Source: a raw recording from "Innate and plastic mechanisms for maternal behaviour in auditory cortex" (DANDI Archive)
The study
The authors imaged calcium in excitatory or inhibitory neurons of the auditory cortex of female mice while playing pure tones, recorded pup distress calls, or calls morphed faster or slower. They ask how much of the cortex's sensitivity to pup calls is innate, and how experience with pups and oxytocin shape it.

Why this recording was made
It is one of many, from animals with and without pup experience; nobody chose it for what it shows, and it may be uneventful. It shows the right auditory cortex in vivo of a virgin female (C57BL/6) co-housed with a mother and litter. Prototypical pup calls, those with the most common interval between syllables, were played; sound times are not stored. One grey two-photon panel shows a calcium indicator (type not recorded) in excitatory neurons; a cell brightens as calcium rises with firing. The clip has 232 frames, about 0.26 s apart, covering 59.14 s (from raw frames 86-319 of 1220). A 3-frame running mean (0.8 s) and slight spatial smoothing blur fast changes. Contrast is fixed; motion and bleaching are uncorrected. The scale is not recorded, and the view may be rotated or mirrored.

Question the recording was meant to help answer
Do excitatory neurons in a pup-experienced female change their activity while prototypical pup calls are played, and if so, which cells and how?

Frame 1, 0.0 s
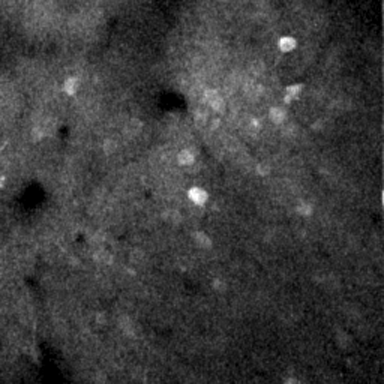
These are excitatory neurons in the auditory cortex of a living female mouse, embedded in neuropil, the felt of dendrites and axons that supplies the diffuse glow between cell bodies. Blood vessels, which lack the indicator, probably account for the dark round and elongated gaps. When an excitatory neuron spikes, voltage-gated channels admit calcium; the indicator binds it and brightens within a fraction of a second, then dims over a second or so as calcium is pumped out. Sound reaches these cells through thalamic and local cortical input, while inhibitory interneurons limit how many fire, so in auditory cortex responses to a given sound are usually sparse. The experiment asks whether pup calls at their most typical rhythm recruit particular neurons in a female that has lived with pups.

At this moment most labelled somata are only slightly brighter than the neuropil, some as faint rings with darker centres, as expected when indicator stays out of the nucleus and calcium is low. Two compact somata are far brighter and look filled throughout. They may be firing, but heavy expression with indicator in the nucleus, often a sign of a less healthy cell, would look the same. Only changes over time can separate these.

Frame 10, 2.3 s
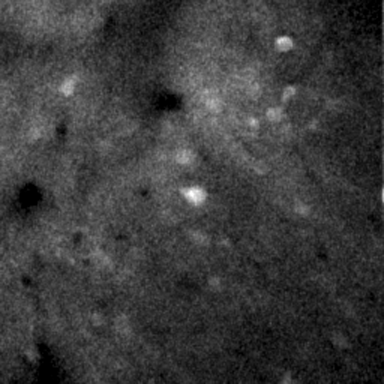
No excitatory neuron starts firing here, but two are probably still clearing calcium from firing around the start of the clip. The upper bright soma rises slightly until about 0.8 s and then falls steadily, losing over a third of its signal by 2.3 s, and the elongated cell below it falls by a similar share from the first frame. Both declines begin while the field is still, before about 1.5 s, and the central soma and its upper neighbour lose only about a tenth, so calcium extrusion explains most of the fall.

The brain does move under the objective from about 1.5 s: vessels and cells shift sideways together, the crisp rings seen around 0.5 to 1 s soften, and several faint somata dim. That change of plane probably adds to the two declines late in the interval. The central soma has gained a pointed extension, probably the base of a dendrite entering the plane, since a neuron does not grow one in a second. It stays bright throughout, so it gives no sign of a brief response to a call, though sustained firing or heavy expression both remain possible.

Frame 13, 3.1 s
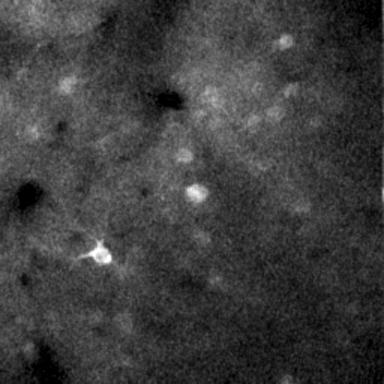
One excitatory neuron has probably begun firing a burst of spikes. Its soma barely stood out from the neuropil at 2.3 s, yet by 3.1 s it is the brightest cell in view, with at least two dendrites lit near their bases. Spikes travelling back into dendrites open voltage-gated calcium channels there too, which would explain why soma and processes brighten together. The indicator forms a bright ring around a dimmer nucleus, the usual pattern in a healthy cell. Because of the running mean, the rise over about three frames could hide a much more abrupt onset.

The tissue is still shifting in depth: the central soma loses its pointed extension and rounds up, supporting the earlier reading, while small somata near the large vessel soften. That shift may sharpen the new cell's outline, and a strongly labelled cell entering the plane is not excluded. No other neuron brightens comparably, so any recruitment is sparse. Without sound times, a pup-call response cannot be told from spontaneous firing.

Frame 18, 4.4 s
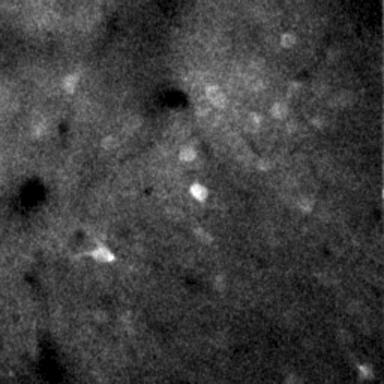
The neuron that flared at 3.1 s is now probably clearing calcium. It stays bright until about 3.8 s, then its soma and dendrites dim gradually, though it remains well above the neuropil at 4.4 s. Pumps and exchangers extruding calcium, followed by slow unbinding from the indicator, would give this fast rise and slower fall. Its upper dendrite can be followed farther from 3.3 to 3.8 s, then fades; calcium spread or a change of depth could explain that.

A second neuron, far from the first, emerges from the neuropil around 3.6 s and is still bright at 4.4 s. It may have begun firing later, but movement into the plane is also possible, because other cells are changing outline: the central soma narrows, and the upper bright soma now shows a ring around a dimmer nucleus. That ring weakens the earlier suspicion that indicator had filled this cell's nucleus. The neurons do not brighten together, so this interval shows no population-wide response.

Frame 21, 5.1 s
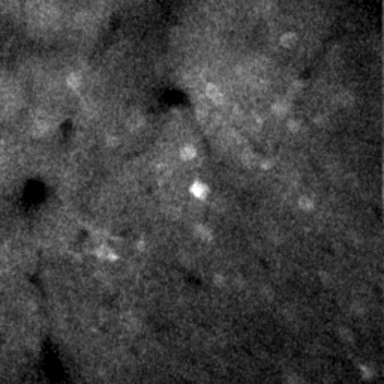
The neuron that flared at 3.1 s keeps losing signal, probably because calcium clearance continues while the focal plane slides off its cell body. Its soma drops from well above the neuropil to a patchy remnant with one bright edge. Its side dendrite fades, yet a more distant stretch of the upper process and a short new segment on the opposite side of the soma become visible. Clearance alone should not reveal new processes as the soma dims, so a depth change must explain part of this fall, and it weakens the earlier reading of the slow decline as purely calcium extrusion.

Other structures support movement: the small vessel beside the central soma fades, that soma regains a point, and a soma on the far left gains a thin process by 4.9 s. The late-brightening neuron near the corner also dims, from either cause. The central soma stays bright, and no new neuron clearly begins firing.

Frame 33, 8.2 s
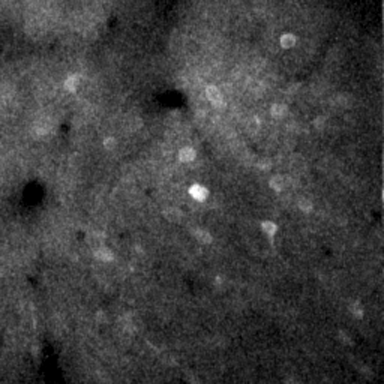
Several scattered excitatory neurons now probably fire in turn rather than together. A soma near the right edge of the field brightens from about 5.4 s, peaks near 5.9 s and then decays. The uppermost right soma, the one that was so bright at the start, rises again from about 6 s to a bright ring with a dim nucleus near 7.4 s, then begins to dim. Another ring emerges from the neuropil and peaks near 7.2 s, and by 8.2 s a soma with a tapering process, probably a pyramidal cell and its dendrite, lights up where nothing stood out at 7.7 s.

Calcium entry during spiking explains these changes better than movement does, because nearby somata and vessels largely keep their outlines at each onset. Slow drift persists, though: somata beside the large vessel sharpen, and the neuron that flared at 3.1 s shrinks to a faint soma without visible dendrites.

Onsets spread over some 2.5 s argue against one synchronous response, but successive calls could still recruit different cells. The central soma stays steadily bright, which increasingly favours heavy expression over brief firing, although its core lies close to the display ceiling and could hide a small rise.

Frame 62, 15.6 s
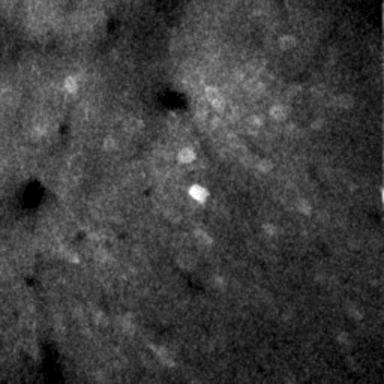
Excitatory neurons continue to fire sparsely and in turn. The probable pyramidal cell peaks near 8.7 s and has lost half its rise by about 11 s. Meanwhile a small soma to the right of the large vessel lights up around 9.0 to 9.5 s with a thin curved process leading from it, as spikes invading a dendrite would do, and both fade within about a second. The soma just above the central one starts at about 9.5 s and peaks near 10.0 s as a ring around a dim nucleus with a dendrite lit beside it, then subsides. A separate neuron on the left, barely distinguishable at 11.8 s, is among the brightest by 13.1 s, its soma and tapering dendrite lit together. By 15.6 s only a small remnant is left.

Bursts of spikes followed by calcium clearance fit best, because the field is nearly still and vessels keep their outlines. The uppermost right soma dips near 9 s and brightens again around 10 to 11.5 s, so it probably fires repeatedly. An elongated process near the lower edge brightens from about 12.8 s and stays visible, by activity or drift. The central soma remains unchanged. This staggered activity could be spontaneous or call-driven.

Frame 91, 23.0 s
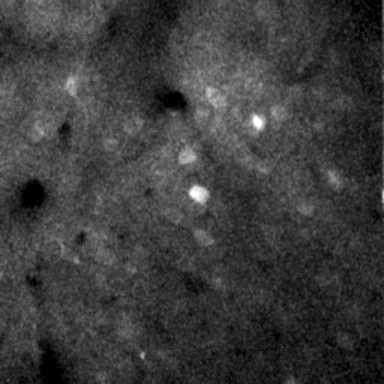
One excitatory neuron to the right of the large dark vessel has probably fired a strong burst. Its soma, barely above the neuropil at 18.2 s, rivals the central soma by 19.5 s, with a thin side dendrite and a short process below it lit too. The ring-shaped neighbour hardly changes and the field is nearly still, so calcium entry explains the jump better than movement. The side dendrite fades by 21.8 s, while the soma shrinks to a compact bright core that persists at 23.0 s. Thin dendrites clear calcium faster because they have more membrane per volume. More than three seconds of bright soma suggests prolonged or repeated spiking.

Other cells are active at different times: the uppermost right soma brightens briefly near 17.7 s, and an elongated cell farther right lights up from about 19.5 s, peaks near 20.7 s with a thin process running from its upper end, and stays well above the neuropil to 23.0 s. Near the lower edge, a bright point at 20.2 s becomes a thin process by 20.7 s and fades by 23.0 s, in a still field, so probably a briefly active dendrite or axon. Recruitment remains sparse and staggered, with no demonstrable link to the calls.

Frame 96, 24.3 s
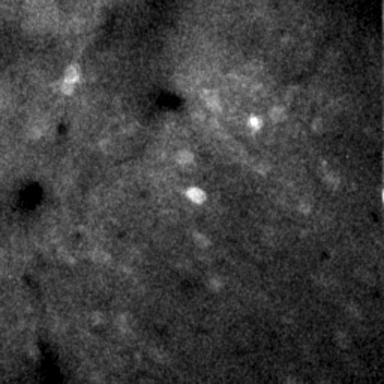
A previously unseen neuron beyond the large vessel, on the side away from the recent burst, has probably fired a burst. It appears between 23.8 and 24.1 s as a bright ring pressed against the soma already visible there, which itself brightens only slightly and makes up the lower lobe. A thin process leading away from the ring's upper end is clearer by 24.3 s. Spiking would raise calcium in one cell and its dendrite while leaving the touching neighbour almost unchanged, whereas a change of depth should alter both.

The tissue is also moving: from about 24.1 s vessels and cells shift slightly sideways together, ring-shaped somata near the large vessel blur, and the central soma regains its point, as in earlier depth shifts. Movement may therefore help the ring into view, and the fading of the soma above the central one cannot be read as falling activity. The bright spot of process near the lower edge has disappeared, continuing its earlier fade. The recently bursting neuron keeps its bright core, so its calcium probably remains high.

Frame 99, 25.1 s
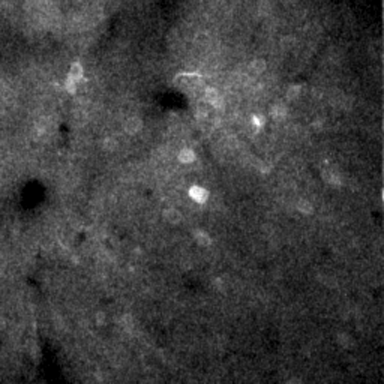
The field has settled back almost to its earlier position, yet the newly bright ring across the large vessel and a thin curved process beside that vessel both remain, which favours calcium entry over movement alone. The ring dims from its peak near 24.6 s while its nucleus becomes clearer and short processes show on both sides, as expected when a neuron begins clearing calcium after a burst; the soma touching it holds nearly steady. The curved process is faint at 24.6 s and becomes a crisp, bright thread by 25.1 s. It is probably a dendrite or axon whose parent soma cannot be identified.

Some change of depth is still likely, because several somata, including one below the central soma, emerge as faint rings around dark nuclei, and small vessels sharpen. The soma above the central one regains definition, so its recent fading was probably movement. The recently bursting neuron keeps a bright but narrower core, consistent with clearance. At the last frame the elongated cell below the uppermost right soma is just starting to rise.

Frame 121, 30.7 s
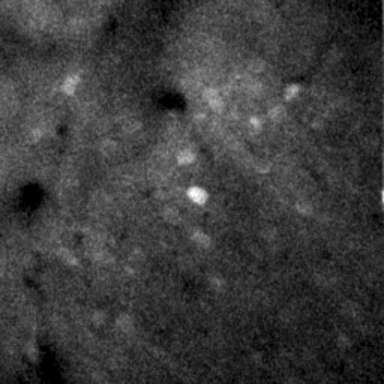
The elongated cell just below the uppermost right soma, the one that was fading in the opening seconds, fires what is most likely a strong burst and then clears its calcium. Barely above the neuropil at 25.1 s, it rivals the central soma by 26.1 s, with a short process lit at one corner, and peaks near 26.6 s. It loses half its rise by about 28.9 s and is still above its starting level at 30.7 s. The ring-shaped neighbour just below it changes little at onset, so calcium entry explains the rise better than movement.

The left neuron that fired near 13 s brightens again, more weakly, around 25.9 s, its soma and tapering dendrite lit together as before, so a second smaller burst is likely. The earlier bursting neuron loses its intense core mostly by 26.9 s, and the ring across the large vessel fades, both consistent with calcium clearance. The curved process fades almost completely over the same period. General softening at 30.7 s suggests renewed movement. Recruitment remains sparse, and a link to the calls cannot be tested here.

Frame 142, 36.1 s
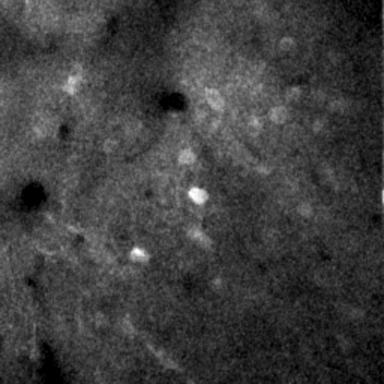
A neuron to the lower left of the central soma has probably just begun firing a burst. It was at most a faint patch from 30.7 to 32.5 s and was not evident at 35.3 s, yet by 36.1 s it is second only to the central soma, brightest on one side. The unchanged central soma and nearby vessels favour calcium entry. Thin processes near the left vessel and the lower edge appear at the same time, by shared activity or a small movement.

The uppermost right soma fires again too: its ring rises from about 32.5 s, peaks near 34.6 s and is falling by 36.1 s, a slower and weaker transient than its earlier ones. The elongated cell below it continues its decline and is near neuropil level by 34.3 s, as expected when calcium is cleared. The left neuron that fired near 13 and 26 s is again modestly brighter around 32 to 33 s.

Around 32.5 to 33 s, thin processes beside the central and upper-left somata become visible without those somata brightening, then fade, which suggests drift. Activity remains confined to a few cells at different times.

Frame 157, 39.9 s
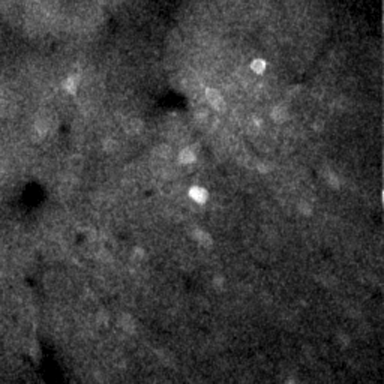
Another excitatory neuron, to the upper right of the large dark vessel, has probably just fired a burst. It is not distinguishable from neuropil through 37.9 s, becomes a ring by 38.7 s and peaks around 39.4 s as bright cytoplasm around a dark nucleus. Nearby somata look much the same at 36.1 and 38.7 s, so calcium entry explains its onset better than movement. By 39.9 s its rim dims and the nucleus contrasts less, perhaps through clearance and slower nuclear calcium, or a small depth shift that also blurs neighbours.

The lower-left neuron falls steadily from 36.1 s to a faint soma by 38.7 s, supporting a brief burst followed by calcium extrusion. Between these events the elongated cell farther right brightens again, peaking around 37.4 to 37.9 s before fading. A tapering process at the lower edge also comes and goes, by activity or drift. Activity therefore remains sparse and staggered, with the central soma unchanged and no demonstrable link to the calls.

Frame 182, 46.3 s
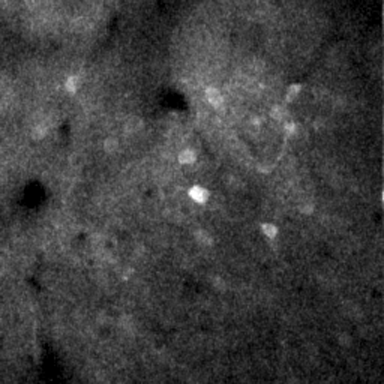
The excitatory network passes through a quiet stretch, then several cells probably fire within about two seconds. The ring-shaped neuron from 39.4 s loses most of its signal by 43.0 s, as expected from calcium clearance after a burst, and no other soma clearly brightens through 44.3 s.

From about 44.8 s the small soma to the right of the large vessel lights up with its curved process, the same pair that lit near 9.3 s, and by 45.3 s a thin straight branch shows nearby. The elongated patch above it is the elongated cell that burst near 26 s, now rising again almost at the same moment. Back-propagating spikes could fill the small soma and its dendrites together. By 46.3 s the thin branch is gone and the curved process has dimmed, while the soma persists, which fits faster clearance in thin processes. The field is nearly still, so movement contributes little.

At 46.3 s the tapered soma to the lower right of the central one brightens again, where it fired near 8.7 s. Both the curved-process neuron and the tapered neuron have thus been active within about 1.5 s of each other twice. The central soma remains unchanged, and calls cannot be assigned to these events.

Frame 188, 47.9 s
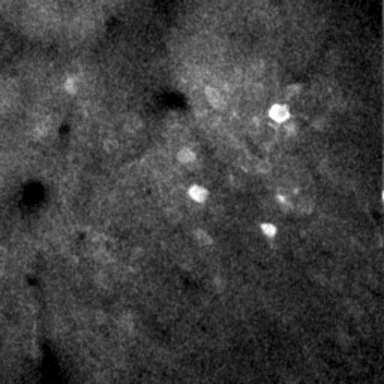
Two excitatory neurons probably burst about a second apart, and the second is still rising. The tapered soma completes the onset suspected at 46.3 s, climbing until about 46.9 to 47.1 s. A thin process below it is clearest early in the rise, supporting the idea of a pyramidal cell whose spikes invade a dendrite. That process then fades while the soma stays bright with only slight dimming, consistent with faster dendritic clearance.

From 47.4 s a faint soma between two upper-right neighbours brightens into a ring, and by 47.9 s it outshines the central soma, with short processes lit at its base. The soma was already visible in the plane and its neighbours barely change, so calcium entry is much likelier than drift. Small bright spots above the tapered neuron also appear from 47.6 s, perhaps active dendrites or part of another cell.

Meanwhile the curved process fades nearly away, probably through clearance with some drift. Close timing could reflect shared input, but call-driven firing remains untestable.

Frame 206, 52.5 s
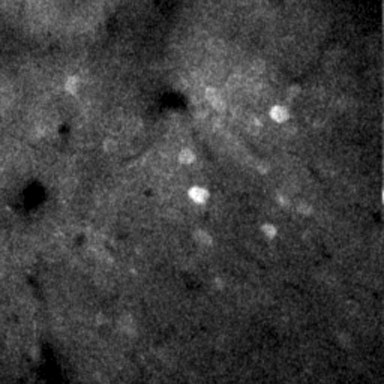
The upper-right neuron finishes its burst and, with its two neighbours, enters calcium clearance. Its soma sits at the display ceiling from about 48 to 50 s, so the true peak and any firing within it are hidden; around 48.6 s a branching process below the soma and a short side process are lit, most likely dendrites invaded by spikes. The branches have largely faded by 49.4 s while the soma stays intense, then dims steadily through 52.5 s, as expected if thin dendrites clear calcium faster. Its earlier dim nucleus looks filled even after the soma falls below the ceiling, perhaps because the nuclear signal fades more slowly, though a small depth shift could do this too.

The bright spots above the tapered neuron become a compact body with a short process at 48.6 s and fade by 51.7 s, so they are more likely part of a third active neuron than isolated dendrites. The tapered soma stops falling and brightens slightly around 49.5 to 50.2 s, as a few extra spikes would do, before declining again. These three onsets, within about two seconds, could reflect shared input, but chance is not excluded.

A process near the lower edge reappears around 49.4 to 50.2 s, by activity or drift. The central soma stays steady, and no other soma clearly begins firing.

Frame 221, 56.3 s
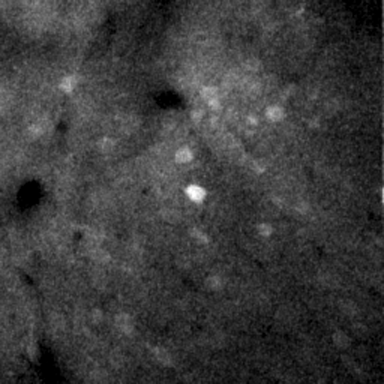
The excitatory network is quiet again, and the neurons that burst between about 46 and 49 s are mostly clearing calcium. The upper-right soma, nearly as bright as the central one at 52.5 s, keeps dimming and by 56.3 s is only modestly above the neuropil, approaching the faint soma it was before firing. Its visible fall has lasted about six seconds since it dropped below the display ceiling near 50 s, longer than one short burst would usually need, so a large calcium load, slow nuclear clearance or some continued spiking probably prolongs it. The tapered soma fades more unevenly in parallel, and the small body above it nearly merges with the neuropil.

The steady neuropil and central soma make bleaching or a general loss of signal an unlikely cause. Drift contributes, however: cells and vessels shift sideways together by 56.3 s, while the central soma regains its point. The lower-edge process lengthens around 54.3 to 55.0 s, then shrinks to a patch, by activity or depth change. No soma shows a clear new burst.

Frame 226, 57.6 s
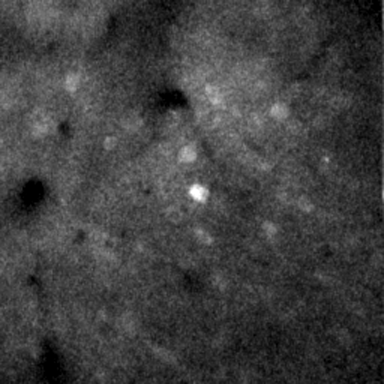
The excitatory network stays quiet, and most of the change comes from the cortex moving in depth. Between about 57.1 and 57.6 s, cells and vessels shift sideways together while different structures come into focus: the small neighbour of the upper-right soma merges with the neuropil, the faint soma below the tapered neuron fades as a dark gap beside it, probably a small vessel, becomes clearer, and a soma on the left gains a rounder, ring-like outline. Calcium clearance would not change vessels and cells together in this way.

The upper-right soma dims only a little further and softens, so calcium extrusion from its burst may be nearly finished, but drift now obscures that last phase. The upper-left soma also dims, again without clear evidence of a drop in firing.

By 57.6 s a tiny bright spot appears in a faint cell-like outline toward the right edge. It could be a locally active dendrite, the start of a transient, or a structure carried into the plane; one frame cannot decide.

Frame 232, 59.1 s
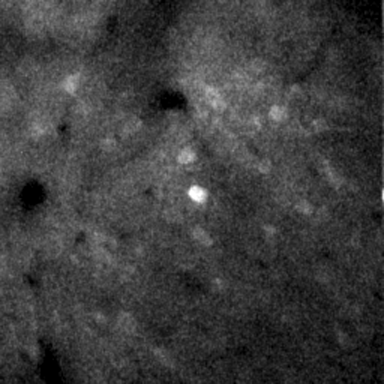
One excitatory neuron may be starting to fire as the clip ends, while the rest of the network stays quiet. The tiny spot toward the right edge strengthens until about 58.1 s and fades by 58.6 s; an elongated body then brightens just below it by 59.1 s. It lies where the elongated cell farther right fired near 20.7 and 37.6 s, and has its slant, so this is probably that cell's third transient, its signal already about half of the earlier peaks and still rising. The spot sits at the cell's upper end and may belong to one of its dendrites. Because the clip stops here, a change of depth bringing the cell into view cannot be excluded.

Some movement is evident: a thin dark line, probably a capillary, sharpens around 58.4 to 58.6 s and then blurs, a faint soma beside it becomes a ring, and a fine process appears beyond the upper-right soma near the end. The central soma rounds up but stays bright, still favouring heavy expression. A soma to its lower right dims, through residual clearance or drift. Across the clip, probable firing was sparse and staggered; without sound times, it cannot be assigned to pup calls.

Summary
Excitatory neurons of the auditory cortex integrate thalamic and local input. Spikes admit calcium, the indicator brightens, and pumps and exchangers then return calcium toward baseline. Here, probable firing was sparse and staggered. Two neurons were already clearing calcium in the opening seconds. One flared near 3.1 s, and others brightened separately between 3.6 and 10 s. Further probable bursts followed near 13.1, 19.5, 20.7, 24.6, 26.6, 36.4, 37.6 and 39.2 s. After a quieter stretch, a small soma with a curved process and an elongated cell above it lit near 45 s, then the tapered neuron, and then an upper-right soma and a small body. Their signals declined, and one cell toward the right edge was rising again as the clip ended.

About seventeen somata showed transients, and at least six did so more than once. Some events lit dendrites along with the soma, as back-propagating spikes would do. Movement in depth also revealed and hid cells, notably around 2.3, 24 and 56 to 57 s, but most transients began in a nearly still field. The central soma stayed bright throughout, probably because of heavy expression. It is not silent for good: in another recording of this field it brightens further, with its dendrites lit.

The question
The movie answers this only partly. It shows that individual excitatory neurons probably changed their activity during the recording: the tapered neuron fired near 8.7 and 47.1 s, the elongated cell farther right near 20.7 and 37.6 s, and the uppermost right soma at least four times. There is no synchronous response across the field, and the onsets bunch together no more than randomly scattered ones would.

It cannot show whether the calls caused these changes. Sound times are missing, there is no silent comparison, and movement is uncorrected. One animal also cannot show an effect of pup experience. Responsive cells therefore cannot be identified.

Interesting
The tapered neuron and the small soma with the curved process were active within about 1.5 s of each other twice, near 8 to 9 s and 45 to 46 s, and again in another recording of the same field, also made with calls. They may share input or be connected. Confidence is moderate to low, because the tapered cell also fires alone, the order of the pair reverses, and the pair was noticed after the fact. Traces from the whole recordings, compared with time-shifted traces, would test this.

Cells that fired repeatedly here could be selective for calls or simply the most spontaneously active ones. In awake rat auditory cortex, a sound drives fewer than 5% of neurons strongly at any instant (PMC2214813), so a small active subset alone does not separate these. Repeated calls and silent trials with stored times would.

The upper-right soma stayed bright for about two seconds at the display ceiling and then declined for some six seconds after its dendrites faded. Continued spiking, a large calcium load or indicator kinetics could explain this; slow exchange with the nucleus is less likely, since calcium crosses the nuclear envelope without measurable delay in hippocampal neurons (PMC1950097). I am moderately confident that the decline is physiological, because the neuropil stayed steady, although drift contributes late. Simultaneous electrical recording and volumetric imaging could separate the causes.

